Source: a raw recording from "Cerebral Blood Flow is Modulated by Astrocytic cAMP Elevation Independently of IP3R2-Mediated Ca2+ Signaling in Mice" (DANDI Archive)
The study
The authors ask whether a rise of cAMP in mouse cortical astrocytes changes blood vessel diameter, and whether that needs calcium release through IP3 receptor type 2. A bacterial enzyme that makes cAMP under blue light (bPAC) was expressed in astrocytes by AAV; control mice, IP3R2 knockouts, startle and whisker stimulation are comparisons.

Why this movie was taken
It is one of many recordings, from the control group for the bPAC mice. Male C57BL/6j, 11 weeks, ketamine-xylazine anaesthesia; somatosensory cortex from above, one-photon macroscope, 560 nm excitation. Astrocytes carry Pink Flamindo, which brightens as cAMP rises; vessels are dark and single cells are not resolved. Left: fluorescence, fixed contrast. Right: smoothed change from the first 18 s (mid-grey none, white brighter, black dimmer; -12% to +12%). Blue light was on from 18.9 to 19.9 s; the even flash then is light leaking into the camera. The clip is an excerpt, 0 to 119.2 s, 150 frames, four raw frames (5 Hz) averaged per frame, about 0.8 s apart. Blood volume, movement and bleaching also alter brightness; motion and bleaching are not corrected. Scale not recorded; the view may be rotated or mirrored.

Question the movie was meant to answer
Does sensor brightness or the appearance of the vessels change after a blue-light pulse in a control mouse, and if so when and where?

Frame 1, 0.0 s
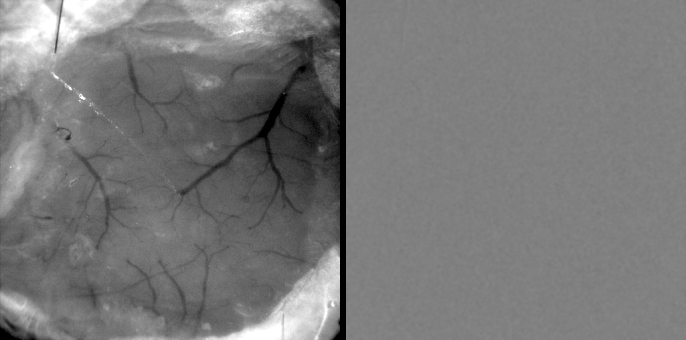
Astrocytes tile this somatosensory cortex and wrap the vessels with endfeet, so they can sense neuromodulators and may influence vascular tone. Their Pink Flamindo brightens as cAMP binds it, and here it gives a diffuse glow pooled from many unresolved cells, probably with some tissue autofluorescence. cAMP is set by the balance between adenylyl cyclases, driven for example by noradrenaline through β-receptors, and phosphodiesterases that break it down. Blood fills the branching surface vessels and stands out dark because haemoglobin absorbs the 560 nm light. The thick trunk with tapering branches is probably a vein, but shape alone cannot settle that, and capillaries are below resolution.

Blue light would drive cAMP synthesis in astrocytes carrying bPAC. This control animal should lack that drive, so the pulse tests what light alone does to the sensor, tissue and blood flow. Any later brightness change must also be weighed against blood volume, which absorbs both excitation and emission, and against bleaching and movement.

At present the cortex is at rest under ketamine-xylazine, which itself alters noradrenergic tone and vessel calibre. The change map is almost uniformly neutral, so sensor signal and blood absorption sit close to their pre-pulse average, with no local cAMP or vascular event detectable. The vessels are sharply outlined and continuous, giving a reference for later calibre.

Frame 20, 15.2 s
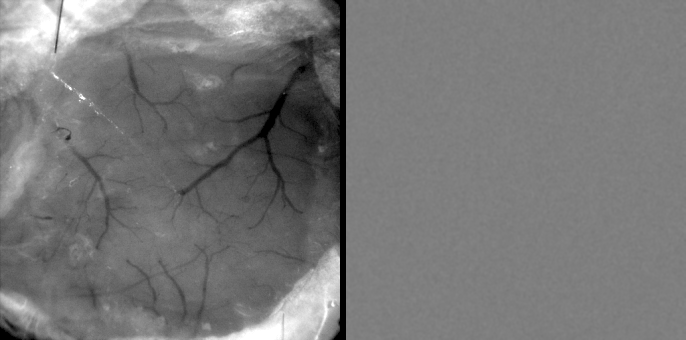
The cortex stays at rest through these 15 s before the pulse: pooled astrocyte cAMP, as Pink Flamindo reports it, and blood absorption both hold steady. The change map stays neutral across the field apart from faint grain, and the surface vessels keep their course and apparent width, with no dark or light edges along them to suggest dilation, constriction or tissue shift.

A steady signal probably means that cAMP synthesis and breakdown in the astrocytes are in balance, with no large burst of noradrenergic drive under anaesthesia. It cannot exclude small or single-cell fluctuations, which pooling would average out, or opposing sensor and blood changes that cancel. Because the map is referenced to this same period, it would also centre any slow drift around zero; none is obvious here, so bleaching is probably slight on this timescale. This gives a quiet baseline against which a sustained change of a few percent after the light should stand out.

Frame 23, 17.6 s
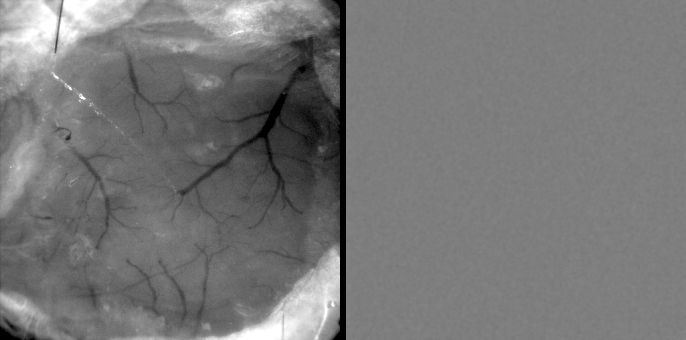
The astrocytes and vessels did not visibly change over these last seconds before the light. Pooled Pink Flamindo signal and blood absorption stay at their baseline: the change map is neutral to within a frame-to-frame flicker well under the few-percent level that would matter, and the surface vessels keep their outlines, with no paired light and dark edges along their walls.

The cortex therefore enters the pulse, due at 18.9 s, without a cAMP rise or vascular swing already under way. Slow vasomotion, which in other preparations cycles roughly every ten seconds, is not apparent in the larger vessels here, although changes in small arterioles could go unresolved. A sustained departure that begins after the pulse would thus be hard to blame on a trend already running, but a single recording cannot separate a light effect from a spontaneous event that happens to coincide.

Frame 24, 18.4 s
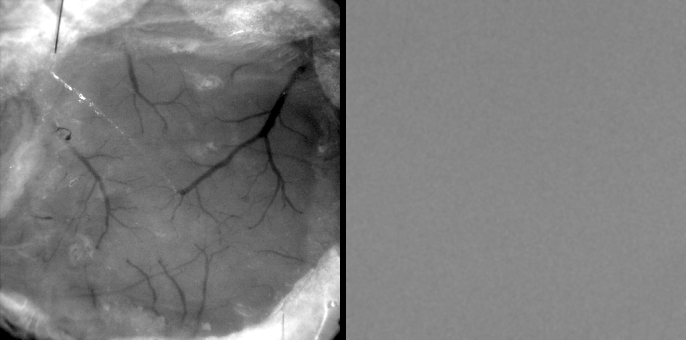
The astrocytes and vessels show no biological change here. The change map lightens by about 0.7%, several times the ordinary flicker of the quiet baseline, so it is small but real. It spreads over everything in view at once: about 0.8% over open cortex, 0.7% over the large blood-filled vessels and 0.6% over the bright tissue rim outside the exposed cortex. A cAMP rise should be far weaker where there are few sensor-bearing astrocytes, and a fall in blood volume should brighten the vascular tree more than its surroundings; neither pattern appears, and the vessels keep their course and apparent width.

The lightening is therefore most likely the first trace of the blue-light leak, since this averaged frame could overlap the pulse onset at 18.9 s. Timing also argues against a cell response, because nothing has yet driven the astrocytes: noradrenaline released in awake cortex takes some 30-40 s to bring astrocyte cAMP to its peak [PMC6981284]. The quiet baseline therefore holds, and any real response should outlast the flash.

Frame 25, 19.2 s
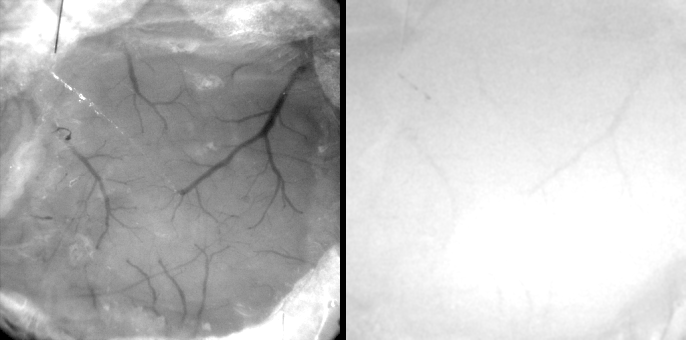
The cortex is now under the blue pulse, and the jump reports mainly light rather than a response of its astrocytes or vessels. Brightness rises within one frame by about 11% over open cortex, 10% over the large vessels and 6% over the surrounding rim, reaching about 13% over one broad patch of cortex where the beam is probably most intense and the map saturates. A jump that also lifts vessels and the rim at once fits leaked light. Speed alone would not exclude cAMP: in a bPAC mouse of this dataset the sensor brightens strongly within a second or so of the light. What separates the two is whether the signal persists once the light goes off.

The large vessels brighten slightly less than the tissue beside them, probably because haemoglobin absorbs light entering and leaving the tissue. Their lumens carry this deficit while their apparent width holds, so it is not evidence of dilation.

mApple-based R-GECO1 is photoactivated by blue light, with a decay half-time of about 0.6-0.9 s [PMC3586699]. Blue light caused little increase in cultured cells carrying only Pink Flamindo, itself built on mApple [PMC5544736], but a brief afterglow would still need care. Saturation hides any biology in the patch for now.

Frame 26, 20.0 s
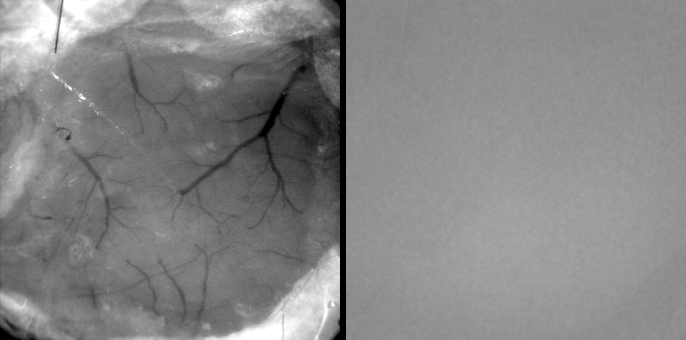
The cortex returns almost to baseline once the blue light ends, so nearly all of the jump was the light itself: astrocytes could not make and then clear that much cAMP within a second. The trunk and branches keep their course and apparent width, and their deficit has shrunk with the light until it is barely visible. This supports haemoglobin absorbing light rather than any change in calibre.

A residue of about 2.3% remains over open cortex and about 1% over the rim, stronger over the patch that was brightest during the pulse. Part of it is probably the tail of the pulse caught in this averaged frame. A tail alone should leave the same fraction of the jump everywhere, yet about 19-23% persists over cortex, most where the beam was strongest, against about 15% over the rim. That excess, under 1% of brightness, would fit a brief photoactivation of Pink Flamindo; in R-GECO1, another mApple-based sensor, this decays with a half-time of about 0.6-0.9 s [PMC3586699]. A small early cAMP rise would look similar, so this frame alone cannot exclude one. Disappearance within a second or two would favour light effects; growth over seconds would favour a cell response.

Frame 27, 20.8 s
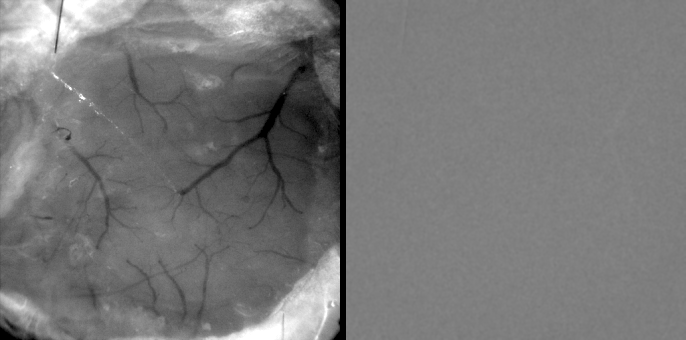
The astrocytes are back at their resting pooled cAMP signal within about a second of the light going off. The 2% residue has gone, leaving the change map neutral to within 0.2% over cortex, vessels and rim, with no patch where the beam was strongest. Astrocytes clear cAMP through phosphodiesterases far more slowly than this: in a bPAC mouse of this dataset the sensor is still some 24% above baseline at the same moment and takes about another minute to fall back. A real rise of that kind would therefore still be visible. The residue was most likely the tail of the pulse together with a small, very brief photoactivation of Pink Flamindo. No clear loss of signal follows either, so the pulse did not measurably bleach the sensor.

The vessels keep their course and apparent width, with no trace of the trunk or branches in the map, so blood volume has not visibly shifted. This rules out only a fast, large effect: slower astrocyte signalling or a delayed vascular response could still develop over the coming seconds.

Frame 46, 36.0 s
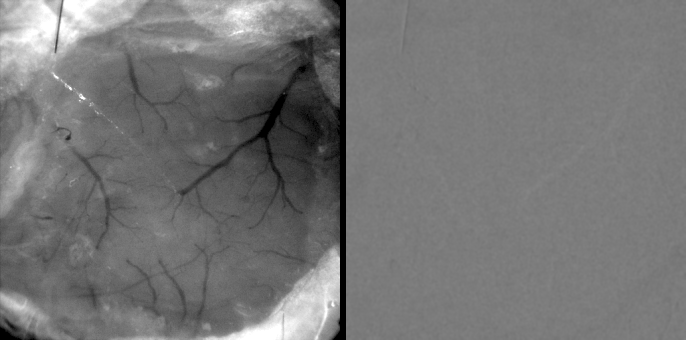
The astrocytes show no pooled cAMP rise in the 16 s after the pulse: the Pink Flamindo signal stays within about 1% of baseline, with at most a slight, diffuse dimming and no patch brightening where the beam was strongest. This extends the earlier null result into the period when a slower response could have built up, and suggests that the light pulse alone does not drive detectable cAMP synthesis here.

The large vessel tree does show a very faint change. From about 31 s its long oblique branch lightens slightly in the map, most clearly at 33.6 s and still at 36.0 s, though its width and course look unchanged. Slightly less blood, or slight narrowing, would let more tissue light through. However, a thin edge also appears along the hair-like object outside the cortex from about 25.6 s, so a tiny shift of the preparation is at least as likely. Growth confined to vessels would favour blood; matching edges elsewhere would favour movement.

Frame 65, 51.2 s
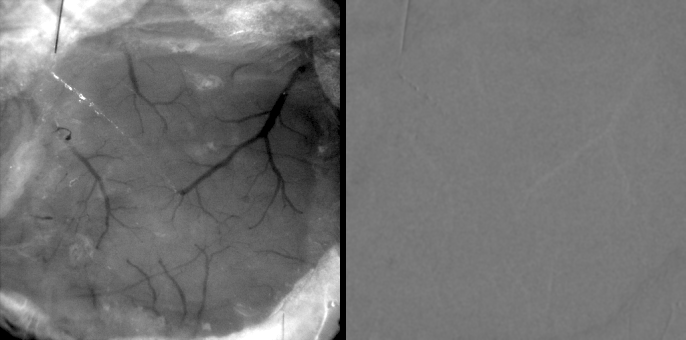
The astrocytes still show no pooled cAMP rise about 31 s after the pulse: Pink Flamindo dims slowly and diffusely, to about 0.65% below baseline, with no patch where the beam was strongest. The rim outside the cortex loses as much or slightly more, so a slow, even loss is more likely to be bleaching or a drift in illumination than a fall in astrocyte cAMP, but a slight gain in tissue blood cannot be excluded.

The large vessel tree stays faintly lighter than its surroundings, by roughly 0.2%. The difference is steady at 38-41 s, slightly larger at 43-45 s, roughly halves at 46-48 s without vanishing, and recovers along the oblique branch and its fork by 51.2 s. The width of the branch looks unchanged. A variation of about 0.1% is only a few times the noise of the measurement; a small change in blood content could produce it, but the frames do not show that, and it has no clear tie to the pulse.

Movement also contributes: the light-dark edges on the hair-like object and nearby glints strengthen steadily throughout. The vessel lightening varies less smoothly than those edges, so drift may not explain all of it.

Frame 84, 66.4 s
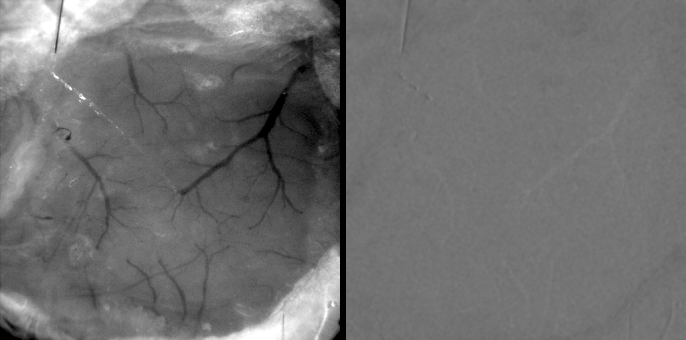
The astrocytes still show no pooled cAMP rise about 46 s after the pulse. Pink Flamindo instead drifts down, leaving the map about 1.1% below baseline. The loss is gradual and extends over the rim outside the cortex, which at about 1.4% dims slightly more than the cortex does; this favours bleaching or a drift in illumination over a fall in astrocyte cAMP. Bleaching under constant light should also have shown before the pulse, however, whereas brightness was flat until about 30 s, so bleaching alone does not account for the time course.

The large vessel tree stays about 0.2% lighter than its surroundings: slightly weaker at 57-60 s and clearer again along the oblique branch at 64.0-66.4 s. Fainter traces follow the smaller surface vessels, but none visibly changes width or course. Even the large vessels have dimmed, by about 0.9%, only less than the tissue. Slightly less blood could do this; so could vessels simply holding more background that does not bleach, which would pale them without any blood change. Persistent paired edges on the hair-like object and glints show that a slight shift also contributes. No distinct vascular response to the pulse emerges.

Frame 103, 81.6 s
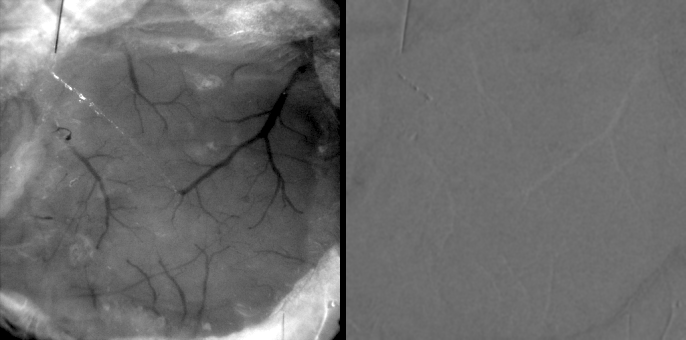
The astrocytes show no delayed cAMP rise about 62 s after the pulse: pooled Pink Flamindo has slipped to about 1.6% below baseline, with no patch recovering or brightening where the blue light was strongest. The rim dims slightly more than the cortex, so bleaching or an illumination drift remains the simplest reading of this shallow, widespread loss, although a slight gain in tissue blood or a small fall in cAMP could contribute.

Faint light traces now follow several separate surface vessels, not just the large tree. They weaken around 71-75 s and are clearer by 79-82 s, a change close to the flicker, while vessel width and course hold. The vessels are not brighter than at baseline: the large ones have dimmed by about 1.2% and the smaller ones by 1.4%, against 1.5% for the tissue, so the traces mark a smaller loss rather than a gain. That can come from bleaching of tissue fluorescence over a steadier vessel background, but slightly less blood or the slow shift of the preparation would look the same. The paired edges on the glints have strengthened again, and the darker band along the cortical margin persists, so movement still contributes.

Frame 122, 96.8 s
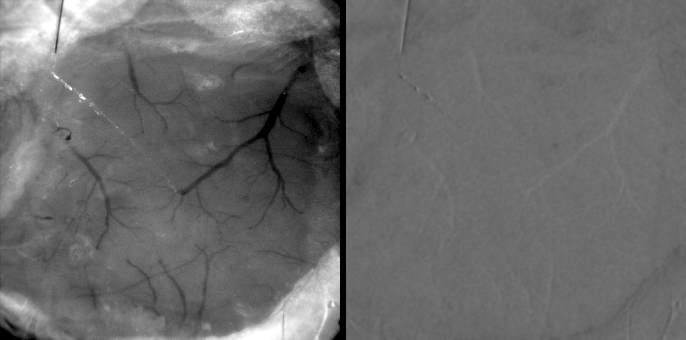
The astrocytes show no delayed cAMP rise by about 77 s after the pulse. Pooled Pink Flamindo continues its shallow decline to roughly 1.9% below baseline, and the area where the blue light was strongest neither brightens nor dims on its own. The smooth loss across cortex and rim still fits bleaching or an illumination drift best, though a small fall in cAMP or a little more tissue blood could hide within it.

The surface vessels keep their branching and, to within a percent or two, their width. Their pale traces in the change map become clearer over this interval: the large tree goes from about 0.25% lighter than the tissue at 82-87 s to about 0.4% at 92 s, then eases to about 0.35% by 96.8 s, with a weaker rise in the smaller trees. This is a small but lasting step beyond the earlier level, not only flicker. The vessels themselves still lie about 1.3-1.6% below baseline, so they have lost less than the tissue rather than brightened. Slightly less blood could contribute, but nothing ties it to the pulse, and the steadily strengthening edges on the hair-like object show that the preparation is still shifting.

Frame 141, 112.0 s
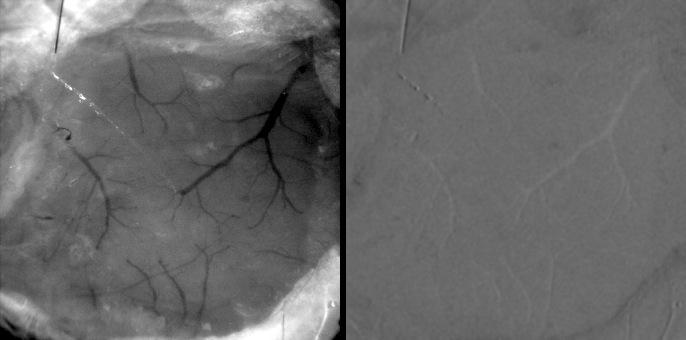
The astrocytes still show no cAMP rise about 92 s after the pulse. Pooled Pink Flamindo lies about 2% below baseline over cortex and slightly lower over the rim, and the area that received most blue light does not stand out. A response that needed a minute or more to build therefore has not appeared either, and a loss shared with the rim remains more like bleaching or illumination drift than a fall in cAMP.

The surface vessels keep their branching and, within a percent or two, their width. Their pale traces soften and sharpen between neighbouring frames, clearest at 104.0 s and weaker at 107-108 s, but the large tree stays about 0.4% lighter than the tissue throughout, so this flicker rides on a lasting difference. Besides uneven bleaching and blood volume, haemoglobin oxygenation could contribute: deoxyhaemoglobin absorbs more strongly than oxyhaemoglobin at 560 nm, so a slow drift in oxygenation under anaesthesia would change vessel brightness without changing calibre. This recording cannot separate these. The paired edges on the hair-like object continue to strengthen, so the slight shift is still under way.

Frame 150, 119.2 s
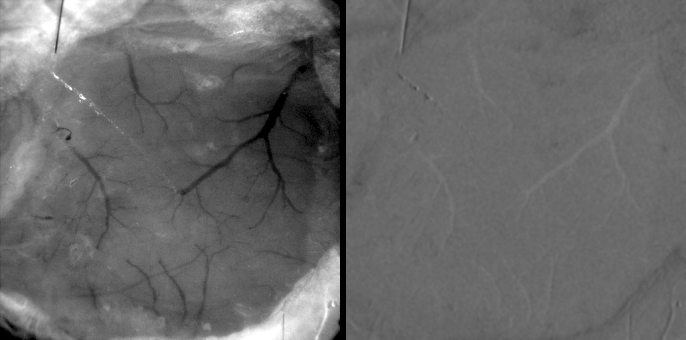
The astrocytes and vessels did not visibly change over these last seconds. About 99 s after the pulse, pooled Pink Flamindo remains roughly 2% below baseline over cortex and slightly lower over the rim, and the most strongly lit area still does not stand out. The surface vessels keep their branching and, to within about 2%, their width; the large tree stays 0.3-0.5% paler relative to the tissue.

In this control animal, then, the pulse produced a brief light artefact followed by no detectable cAMP rise or clear change in large-vessel calibre. The slow dimming has no step at the pulse, is shared with the rim and recurs in other control recordings, so bleaching or illumination drift is the likeliest cause. The pale large tree is less settled: another recording of this mouse dimmed just as much with much fainter vessel traces and almost no movement. The paling also lies more along one side of the oblique branch, as a shift would produce. A slow shift is therefore a likely contributor, while a little less blood, slight narrowing or a change in oxygenation remain possible.

The null result has limits. The sensor reports a large, minute-long rise in a bPAC mouse of this dataset, but nothing here shows that it would respond in this animal, and brief changes in fine arterioles or single astrocytes would be missed.

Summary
Astrocytes set cAMP by balancing adenylyl cyclases against phosphodiesterases, and their endfeet place that signal beside vessels whose tone it may influence. Here Pink Flamindo reports pooled astrocyte cAMP, while haemoglobin makes the vessels dark. From 0 to about 18 s the anaesthetised cortex was quiet, with no cAMP or vascular event. At 19.2 s the blue light raised brightness by about 11% over open cortex, 10% over the large vessels and 6% over the rim. About 2% remained at 20.0 s and none by 20.8 s, far too quick a return for astrocytes clearing cAMP.

No cAMP rise followed. Brightness held until about 30 s, then fell gradually to roughly 2% below baseline by 119.2 s, over the rim as well as the cortex, while vessel branching held and width changed by no more than about 2%. The vessels dimmed less than the tissue, so they looked paler beside it: the large tree by about 0.2% from 31-36 s and about 0.45% at the end, the smaller vessels by about 0.1%. Bleaching or illumination drift probably explains the shared dimming. It does not fully explain the pale large tree, to which a slow shift of the preparation probably contributes.

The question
Sensor brightness changed with the pulse only as a brief light artefact (first trace 18.4 s, peak 19.2 s, residue 20.0 s), strongest over one patch of cortex. By 20.8 s it was gone, and through 119.2 s no cAMP-like rise appeared anywhere. In a bPAC mouse of this dataset, by contrast, the sensor stayed about 25% brighter for many seconds and took about a minute to recover. Large vessels kept their apparent calibre, but they slowly paled relative to tissue across several trees (36.0, 81.6, 119.2 s), without a step at the pulse.

The movie answers partly. It argues clearly against a large, lasting cAMP rise or large-vessel change in this animal. It cannot exclude small or cancelling changes, fine arteriolar responses or a very slow effect of light, and it does not show that the sensor was responsive here.

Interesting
Surface vessels gradually lost contrast against tissue, most clearly late in the recording. Another recording of the same mouse, with a similar loss of brightness but almost no movement, showed only about 0.17% in the large tree. A shift therefore seems a likely contributor, with tissue bleaching over a more stable vessel background, less blood or higher oxygenation also possible. The trend is fairly certain, its cause is not. No-pulse recordings, motion correction and two-wavelength reflectance could separate these.

Large vessels brightened slightly less than the tissue beside them during the pulse (10.0 against 10.6% at 19.2 s), probably because haemoglobin absorbs light. In bPAC mice, astrocytes beneath large vessels might then receive less activating light. I am moderately confident of the absorption and less so of the consequence. Two-photon imaging of sensor responses beneath and beside vessels, at graded powers, could test it.

Pink Flamindo showed no lasting photoactivation or clear step of bleaching by 20.8 s. At 20.0 s, however, a larger share of the jump persisted over cortex than over rim, more than a simple tail of the pulse predicts. A brief photoactivation, as in the related R-GECO1 with its half-time of 0.6-0.9 s [PMC3586699], is plausible, although blue light did little to Pink Flamindo alone in cultured cells [PMC5544736]. Confidence is low, because the pulse tail overlaps it. Faster frames, repeated pulses, tissue without sensor, and a forskolin or noradrenaline challenge would test this and sensor function.

